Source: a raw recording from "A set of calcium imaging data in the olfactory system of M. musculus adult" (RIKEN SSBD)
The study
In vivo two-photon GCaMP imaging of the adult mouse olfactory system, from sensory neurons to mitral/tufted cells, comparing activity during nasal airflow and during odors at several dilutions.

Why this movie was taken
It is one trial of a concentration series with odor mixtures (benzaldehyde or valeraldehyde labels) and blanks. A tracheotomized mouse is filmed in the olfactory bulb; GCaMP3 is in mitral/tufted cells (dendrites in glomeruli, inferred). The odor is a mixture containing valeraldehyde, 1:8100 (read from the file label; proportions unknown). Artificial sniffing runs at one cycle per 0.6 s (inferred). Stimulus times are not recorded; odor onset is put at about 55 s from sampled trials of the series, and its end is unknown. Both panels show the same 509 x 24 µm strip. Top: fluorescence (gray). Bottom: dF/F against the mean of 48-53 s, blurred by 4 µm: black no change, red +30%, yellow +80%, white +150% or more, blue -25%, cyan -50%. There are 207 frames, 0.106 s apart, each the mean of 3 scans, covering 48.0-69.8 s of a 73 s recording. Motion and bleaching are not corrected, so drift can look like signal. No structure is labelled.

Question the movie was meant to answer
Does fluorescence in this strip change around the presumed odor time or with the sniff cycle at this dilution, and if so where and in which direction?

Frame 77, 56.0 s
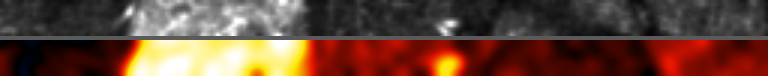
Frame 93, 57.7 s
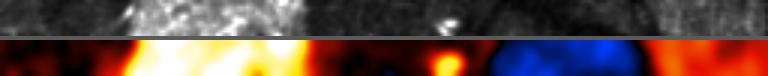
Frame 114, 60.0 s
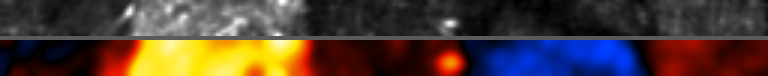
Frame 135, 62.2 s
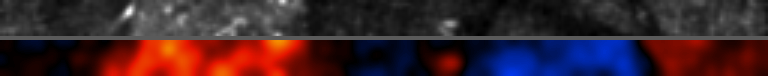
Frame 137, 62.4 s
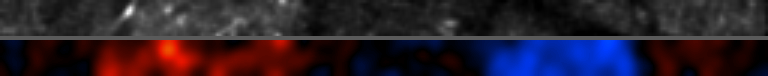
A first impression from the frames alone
One-sniff excitation turns into suppression that outlasts the odor-excited neighbor. Frames: the territory makes a crest of about 15% near 56.2 s, above every pre-odor crest. It then sinks over the next sniffs to 15-20% below baseline and stays there while the excited glomerulus clears its calcium (61.4-62.7 s). The suppression therefore does not track the neighbor's activity moment by moment. Established knowledge: suppressed mitral/tufted calcium can come from interglomerular inhibition, but in other work it usually accompanied reduced glutamate input. Inference: delayed inhibition, or early sensory excitation followed by loss of airflow drive (antagonism, adaptation or presynaptic inhibition). The reversal of sign within about a second is unusual, and the notes report the same order in two stronger odor trials.

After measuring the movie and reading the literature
Weak odor dims an airflow-driven glomerulus
In one trial with a weak odor, a glomerulus that normally brightens with every artificial sniff dimmed and lost most of its sniff rhythm for several seconds, while the brief brightening just before it was mostly a diffuse glow shared with dark areas nearby and not a clear excitation of that glomerulus.

What cannot be tested comes first. There is one trial per condition, no axial motion measure, no sensory-input signal and no drug, so the cause of the suppression is open. The blank is a weak control.

The territory between the small bright structure and the strip's end is an airflow-driven glomerulus (identity inferred). Before odor it follows each artificial sniff, 1.67 times a second, by about ±20%. The reader saw one larger crest near 56.2 s, then a drop that outlasts the excited neighbour.

The raw crest exists (1 event): +0.38 against 0.20±0.04. But the extra light is as strong in the dark gap beside the territory as in its lobes. Subtracting any of three gaps leaves 0.15-0.20, no more than before odor, and a fit of haze plus sniff pattern agrees. The tests are not blind: they find excitation in other odor trials (0.87 and 0.54), and an injected excess of 0.18 is found in 12 of 12 crests. One of 0.05 is mostly missed. So a large one-sniff excitation is not supported at 1:8100; a very small or evenly spread one remains possible. Excitation then suppression is real in 2 of 3 other odor trials.

The suppression is real in this trial: -0.45 late in odor and -0.26 at 64.5-66.5 s, while the neighbour reaches baseline at 62.8 s. Recovery starts near odor offset. Sniff amplitude falls from 0.21 to 0.053 and returns to 0.18. Across odor trials suppression appears in 3 of 4; benzaldehyde 1:900 stays excited and keeps its rhythm.

Evidence against my reading: the dimming follows resting brightness almost as well as the sniff pattern (r -0.94 and -0.98). With brightness held constant the link holds here and in benzaldehyde 1:300 (-0.89, -0.87) but not at valeraldehyde 1:2700 (-0.33). A focus change could mimic part of this, though neighbours brighten at the same time and lateral shift is 0.12 µm or less.

Could display processing have made it? The raw crest is partly a product of averaging over a region that includes diffuse light. Three-scan averaging and blur cannot create seconds of suppression, and nothing is clipped in the territory.

Lateral inhibition and loss of sensory drive both remain; I lean slightly to the latter. Nearest known work opened: biphasic responses in 26 and pure suppression in 54 of 748 glomerulus-odor pairs by glutamate imaging. The probable source paper could not be opened, and its Figure 6/S6 may plot these traces. I rate this as a new case of a known kind.

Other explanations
Rivals to the description: 1) Weak true excitation then suppression at 1:8100, about 25%. For: the order is real in 2 other odor trials; an excess up to about 0.05 would be missed. Against: no territory-specific excess by 3 of 3 gaps or the fit. 2) Axial movement, drift or bleaching, about 5%: dimming follows resting brightness (r -0.94), as a focus change would, and axial movement cannot be measured; but neighbours brighten, the level recovers and lateral shift is 0.12 µm or less. Rivals for mechanism, a separate question that these data cannot settle: a) Delayed interglomerular inhibition, about 35%: starts about one sniff after the neighbour; quick rebound near offset at 1:2700 and benzaldehyde 1:900; against, suppression here outlasts the neighbour while recovery is quicker at 1:2700 with a similar neighbour response (2.96 vs 2.45), one trial each. b) Loss of sensory drive by receptor antagonism, inverse agonism or adaptation, about 45%: relative sniff amplitude also falls (0.20 to 0.095); the excited glomerulus loses its rhythm after odor (0.094 to 0.014); against, no sensory-axon or glutamate signal, and presynaptic inhibition would look alike. c) Other or mixed, about 20%.

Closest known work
Nearest: PMC8059884 (Dynamics of Glutamatergic Drive, 2021), passages opened: biphasic responses in 26 of 748 and pure suppression in 54 of 748 glomerulus-odor pairs by glutamate imaging; suppressed mitral/tufted calcium nearly always accompanied by suppressed glutamate. Same: slow suppression and biphasic order. Differs: glutamate measured; no airflow-rhythm test in the passages read. What is left as new: one trial in which suppression goes with loss of an airflow rhythm and outlasts the excited neighbour. PMC11908152, passages opened: mitral/tufted glomeruli with suppression and non-monotonic concentration responses, explained by inhibition; awake. PMC7335155, passages opened: mixture antagonism widespread in sensory neurons; candidate cause only. PMC7378796, passages opened: sniff locking without odor. PMC13116878, passages opened: basal glomerular activity depends partly on airflow and permits graded decreases. PMC6597857, passages opened: inhalation-linked suppression in 8 of 93 mitral and 5 of 240 tufted pairs.

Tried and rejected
Lateral drift as cause (0.12 µm or less here; 0.5-0.7 µm late in benzaldehyde 1:300). A large territory-specific crest at 1:8100. Pattern correlation as proof of haze: dropped, null SD 0.39. 'Dimming is the inverted sniff pattern' as a general rule: dropped, since resting brightness explains most of it and the partial r is -0.33 at valeraldehyde 1:2700. Large sniff-phase shift: crest phase moves only about 10-25 degrees. Exponential recovery times: unconstrained or at bounds. Undershoot of the excited glomerulus having its own sniff pattern: r -0.25, not shown. Not run: axial motion, averaging over repeats (one trial per condition), sensory-axon or glutamate imaging, pharmacology.

